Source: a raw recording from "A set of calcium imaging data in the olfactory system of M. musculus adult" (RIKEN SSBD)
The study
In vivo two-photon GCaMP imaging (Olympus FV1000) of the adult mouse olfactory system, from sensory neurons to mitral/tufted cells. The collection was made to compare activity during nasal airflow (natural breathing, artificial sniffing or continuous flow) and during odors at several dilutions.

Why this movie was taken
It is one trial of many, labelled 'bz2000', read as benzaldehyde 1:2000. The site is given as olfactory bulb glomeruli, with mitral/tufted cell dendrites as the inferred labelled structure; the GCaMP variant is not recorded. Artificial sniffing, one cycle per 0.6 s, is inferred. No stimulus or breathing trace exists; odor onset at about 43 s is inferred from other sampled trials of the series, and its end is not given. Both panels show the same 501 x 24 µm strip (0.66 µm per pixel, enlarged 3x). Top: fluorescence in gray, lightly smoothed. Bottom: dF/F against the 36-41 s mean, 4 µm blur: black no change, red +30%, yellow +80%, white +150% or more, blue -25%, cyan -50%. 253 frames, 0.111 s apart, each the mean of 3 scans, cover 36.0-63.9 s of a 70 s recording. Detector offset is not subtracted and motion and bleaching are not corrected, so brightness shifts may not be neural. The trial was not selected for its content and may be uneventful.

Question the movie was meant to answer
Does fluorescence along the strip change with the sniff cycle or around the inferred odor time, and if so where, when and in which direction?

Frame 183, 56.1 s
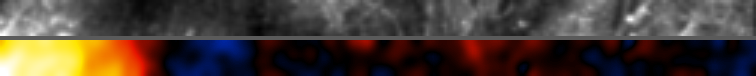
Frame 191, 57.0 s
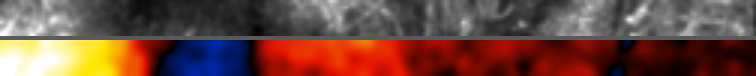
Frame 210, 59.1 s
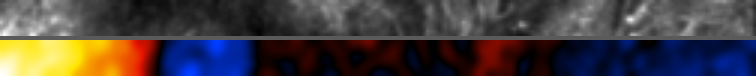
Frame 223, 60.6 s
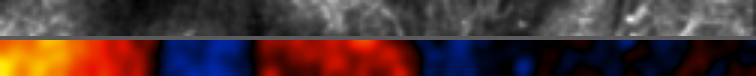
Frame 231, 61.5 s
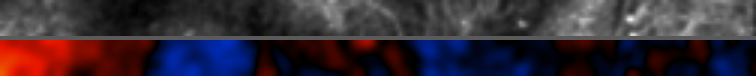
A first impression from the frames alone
The end glomerulus keeps or increases its phase lead while its response collapses. Seen and measured in the notes: the two channels were nearly synchronous before odor, the end glomerulus led by about 0.1 s during odor and by about 0.15-0.3 s after 56 s. It still peaked about 0.2 s ahead at 61.7-62.5 s, when its amplitude was only about +30%. Established: stronger odor drive usually means earlier firing in a sniff, so a fading response should drift later. Inference: latency here is not set by drive strength alone. Residual odor leaving the mucosa could excite this channel in a different part of the airflow cycle from mechanical drive. Mid-strip may instead have become later during rebound. A lead of 0.3 s in a 0.6 s cycle is half a period, so lead and lag cannot be told apart.

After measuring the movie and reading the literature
One glomerulus shifts its sniff timing after odor
In one recording, one of six smell-processing regions clearly moved its rhythm about a quarter of a sniff cycle earlier when the odor apparently ended, then slid back toward its old timing as its activity faded; the cause is untested.

The claim cannot be taken to a cause here: there is no airflow or valve trace, no repeat trial and no other movie, and odor-off is inferred. What follows concerns one glomerulus of six regions, in one trial.

The strip holds several glomeruli moving with a 0.6 s airflow rhythm. The reader proposed that the left-end glomerulus keeps or increases its lead over mid-strip while its odor response collapses.

A lead exists and the end glomerulus is the channel that moves. A right-hand region without a slow odor response is an internal clock. Against it, the end glomerulus advanced by about 0.05 s during odor and stepped about 0.14 s further at 58-60 s; the largest step in event-free stretches was 0.04 s. All 12 cycles after 56.5 s peaked earlier than all 16 odor cycles. Mid-strip moved 0.02 s, and earlier, so it is not the source. The other regions showed no comparable step; a strip touching the end glomerulus followed it and may be its scattered light.

The wording is wrong in direction. The step came at about 55.7-57 s, while mean fluorescence was rising and sniff modulation was small. As the response then collapsed, the lead shrank from 0.27 to 0.12 s, as ordinary latency rules predict. By the last two seconds the excess over the odor phase was 0.03 s relative to the clock, within the null, and two other regions had moved by more.

One part of the reader's inference survives. At equal mean fluorescence the lead over the clock was about 0.17 s during odor and 0.30 s after it, and the brightest moment, just after onset, lacked the advance. So activity level alone does not set the phase.

A fading early component added to the airflow rhythm fits from 59 s, but a single fixed phase fits nearly as well, and the component's constancy depends on an unknown baseline gain. Only a return to the during-odor phase is clearly ruled out. Residual odor washed out by clean air would place the fall where other glomeruli rise; this held roughly at 56-62 s with wide intervals, and not at 61.5-63.9 s. Release from inhibition, or altered delivery after valve switching, fits as well.

Frame averaging, thinning, clipping, detrending, indicator decay and motion were checked and do not produce the step.

The nearest paper opened, PMC4672005, reports millisecond delays with dilution and adaptation; the step after odor-off is what is left as new. The probable source paper could not be read.

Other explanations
1. Circuit off-response (release from inhibition when other odor channels switch off). For: coincident mid rebound, second rise in F, drop in modulation. Against: mid also rebounds yet moves only -0.023 s. Not tested directly. ~35%.
2. Altered odor timing at the nose after valve switching. For: no valve record. Against a pump change: r2, r1 and mid move 0.04 s or less at 58-60 s relative to the odor epoch. Merges with residual odor. ~12%.
3. Drive strength alone (stronger = earlier). For: after 58 s lead falls with F, almost monotonically. Against: differing phase at equal F; onset without advance. ~12%.
4. Indicator saturation or waveform change. Against: F higher at onset without the step; a fixed-phase GCaMP decay model shifts <0.01 s. ~4%.
5. Artefact. ~2%; see tried_and_rejected.
6. Mid-strip moved instead: rejected.

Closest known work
Nearest opened: PMC4672005: awake mitral/tufted spikes; dilution and adaptation delay excitatory responses by a few ms (sharp ones ~7-24 ms). Same: weaker drive, later response, as in the 58-63 s drift here. Left as new: a ~0.15 s step earlier after odor-off, at a mean activity also seen during odor.
PMC7378796 (passages): mitral cells phase-advance with odor. Same: the 0.05 s during-odor advance. Differs: no post-odor period in passages read.
PMC13066794 (passages): persistent post-odor OFF responses in mouse bulb, anticorrelated with ON. Same: rebound and after-activity. Differs: no sniff phase in passages read.
PMC3610170 (passages): apparent offset responses can come from sniff bursts. Differs: rhythm here is constant.
PMC3027679 (passages): nasal flow rate reshapes bulbar response; no post-odor timing in passages read.
PMC13116878 (passages): summarises Iwata 2017 on airflow responsiveness; no post-odor phase.
PMC3626767 (not opened, abstract only): retronasal odor evokes glomerular input.

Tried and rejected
Could excerpting, averaging or display have made it? Sampling at 9.03 Hz: aliases of airflow harmonics 2-9 fall at 0.70-4.30 Hz, none on 1.67 Hz. Odd-only and even-only frames give the same phases within 0.022 s. Averaging 3 scans affects all regions alike. A non-airflow rhythm such as heartbeat aliased onto 1.67 Hz in one glomerulus only was not tested and is unlikely. Display clipping: at most 0.9% of end pixels; unsaturated pixels identical. Offset not subtracted: affects amplitudes in F0, not phase.
Slow trend: fixed-phase simulations bias <0.005 s; detrend orders 2-5 agree within 0.015 s. GCaMP decay <0.01 s. All four sub-columns of the end agree. No duplicate frames; x-shift at most 0.3 px. No raw 28 Hz data to recheck.
My own corrections: a check lead correlations invalid (phase wrap), redone; a check null for the end included odor onset, redone; my earlier claim of a distinctive lead beyond odor phase in the last 2 s withdrawn; earlier 'near-constant component phase' now conditional on baseline gain. From 58 s all simple models fit worse than from 59 s, so 56-58 s is a transition.

